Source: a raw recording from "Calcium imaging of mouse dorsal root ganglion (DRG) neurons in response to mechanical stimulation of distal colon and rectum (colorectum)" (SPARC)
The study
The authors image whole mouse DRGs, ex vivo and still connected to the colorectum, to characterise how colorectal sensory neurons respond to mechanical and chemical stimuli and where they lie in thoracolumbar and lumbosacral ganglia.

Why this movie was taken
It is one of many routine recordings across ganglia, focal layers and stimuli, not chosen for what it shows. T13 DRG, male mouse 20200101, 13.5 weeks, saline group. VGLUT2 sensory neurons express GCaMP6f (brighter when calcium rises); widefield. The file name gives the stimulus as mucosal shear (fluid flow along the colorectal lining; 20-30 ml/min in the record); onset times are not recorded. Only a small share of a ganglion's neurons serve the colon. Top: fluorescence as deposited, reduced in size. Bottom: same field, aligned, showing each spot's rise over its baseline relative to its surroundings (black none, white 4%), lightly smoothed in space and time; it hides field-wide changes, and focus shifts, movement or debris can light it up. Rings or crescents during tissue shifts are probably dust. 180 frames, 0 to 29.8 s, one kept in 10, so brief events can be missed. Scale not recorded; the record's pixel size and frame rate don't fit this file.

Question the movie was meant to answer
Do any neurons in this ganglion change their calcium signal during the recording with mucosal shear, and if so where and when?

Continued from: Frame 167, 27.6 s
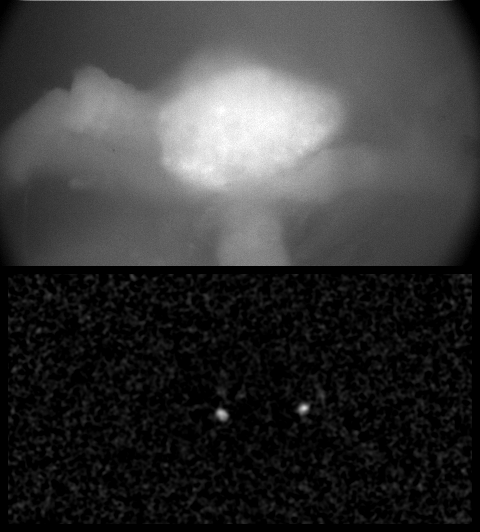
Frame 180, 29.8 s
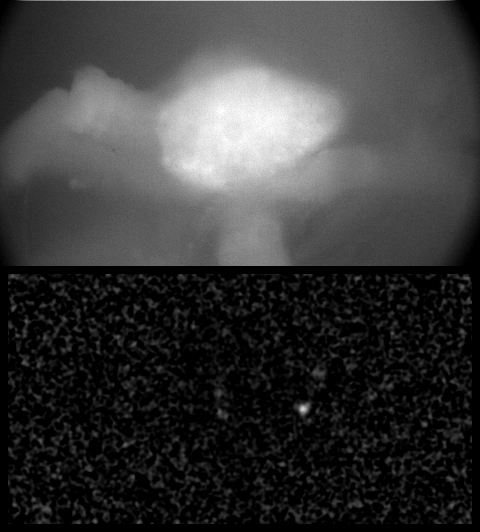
The two clearest neurons now diverge: the marginal cell near the tapered end probably keeps firing, while the body soma nearer the stalk slows or stops. The marginal soma holds a high calcium signal through 29.8 s, more than three seconds after its rise began, easing only slightly, so entry still roughly matches clearance. The body soma stays bright to about 28.3 s, then falls to about half of its peak by 29.6 s, as expected when clearance takes over. Its weak neighbour persists faintly. The brief burst beside the long-firing cell has cleared by about 28.8 s. A faint, broad patch near the tapered end at 29.5–29.8 s matches no earlier soma and is too weak to call a response; the last frame is also noisier. The body soma that brightened at about 4 s is still bright.

So a small set of neurons did change calcium, most strikingly the tapered-end cell from about 7.5 to 25.5 s. Their staggered episodes, recurring in several cells, look more like ongoing firing than one shared response, but without a shear onset, neither can be assigned.

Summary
Sensory neurons in the T13 ganglion carry spikes from peripheral endings. Spikes reaching the soma open calcium channels, so GCaMP6f brightens, then fades as calcium is cleared. Most VGLUT2 neurons show no detectable local rise, but a small set changes cell by cell. From 0 to about 10 s, body and stalk-side marginal neurons brighten and recover at different times, several of them two or three times, as expected from separate bursts. One body soma brightens at about 4 s and stays bright to the end. A neuron near the tapered end rises from about 7.5–8.0 s, stays high until about 20.9 s and falls to a trace by about 25.5 s. That duration probably needs repeated calcium entry. A small marginal neuron peaks at 12.8 s, and another, nearer the tapered end, from about 17 to 22 s. Near 26.3 s that last neuron fires again, together with a soma beside the long-firing cell and a body soma nearer the stalk; only the marginal one is still near its peak at 29.8 s.

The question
Partly. Several neurons change their calcium signal during the recording. The clearest is the tapered-end cell (about 7.5–25.5 s; frames at 10.3 and 20.5 s), then the marginal neuron beside it (about 17–22 s and 26.3–29.8 s; frames at 20.5 and 29.8 s) and a body soma (from about 25.5 s; frame at 27.6 s). The first strongest body cell and three stalk-side marginal cells also burst (frames at 0, 1.8, 5.8 and 8.2 s). Sideways movement of the ganglion is far too small to make these rises. The moving crescent along attached tissue at 10.3 s is not counted. The movie cannot show that shear caused any of these changes: onset is unknown, starts are staggered, no labelled baseline exists and no cell is identified as colonic. In a recording of the same layer of this ganglion during probable colorectal distension, spots at the same places as several of the early cells also fire at staggered times, so their activity is not specific to shear.

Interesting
First, the tapered-end neuron stays raised for about 17 s and decays with a time constant of about 3 s, whereas GCaMP6f in DRG somata usually recovers within 1–2 s (PMC6513768). It could be a slowly adapting afferent or a spontaneous discharger. I am confident of the long rise, not its cause. Repeated timed shear, retrograde tracing from the colon and cutting the nerve would separate these.

Second, one stalk-side marginal soma peaks near 0.7, 4.2 and 8.2 s, then is almost silent. This could reflect intrinsic bursting or rhythmic colonic contractions. I am confident of the three peaks, but confidence in a rhythm is low, because there are only three. Longer recording with colonic pressure, and relaxing only the colon, would test it.

Third, two tapered-end neurons and a body soma well away from them climb within half a second near 26.3 s, then diverge. Shared input or chance are both possible. Coupling through satellite glia is known in other DRG work, but neuron–glia dye coupling was absent in 3-month-old mice (PMC9916822), close to this animal's age, and one of the three cells is not a neighbour, so I think it unlikely here. Repeated timed stimuli, then gap-junction block, would test this.

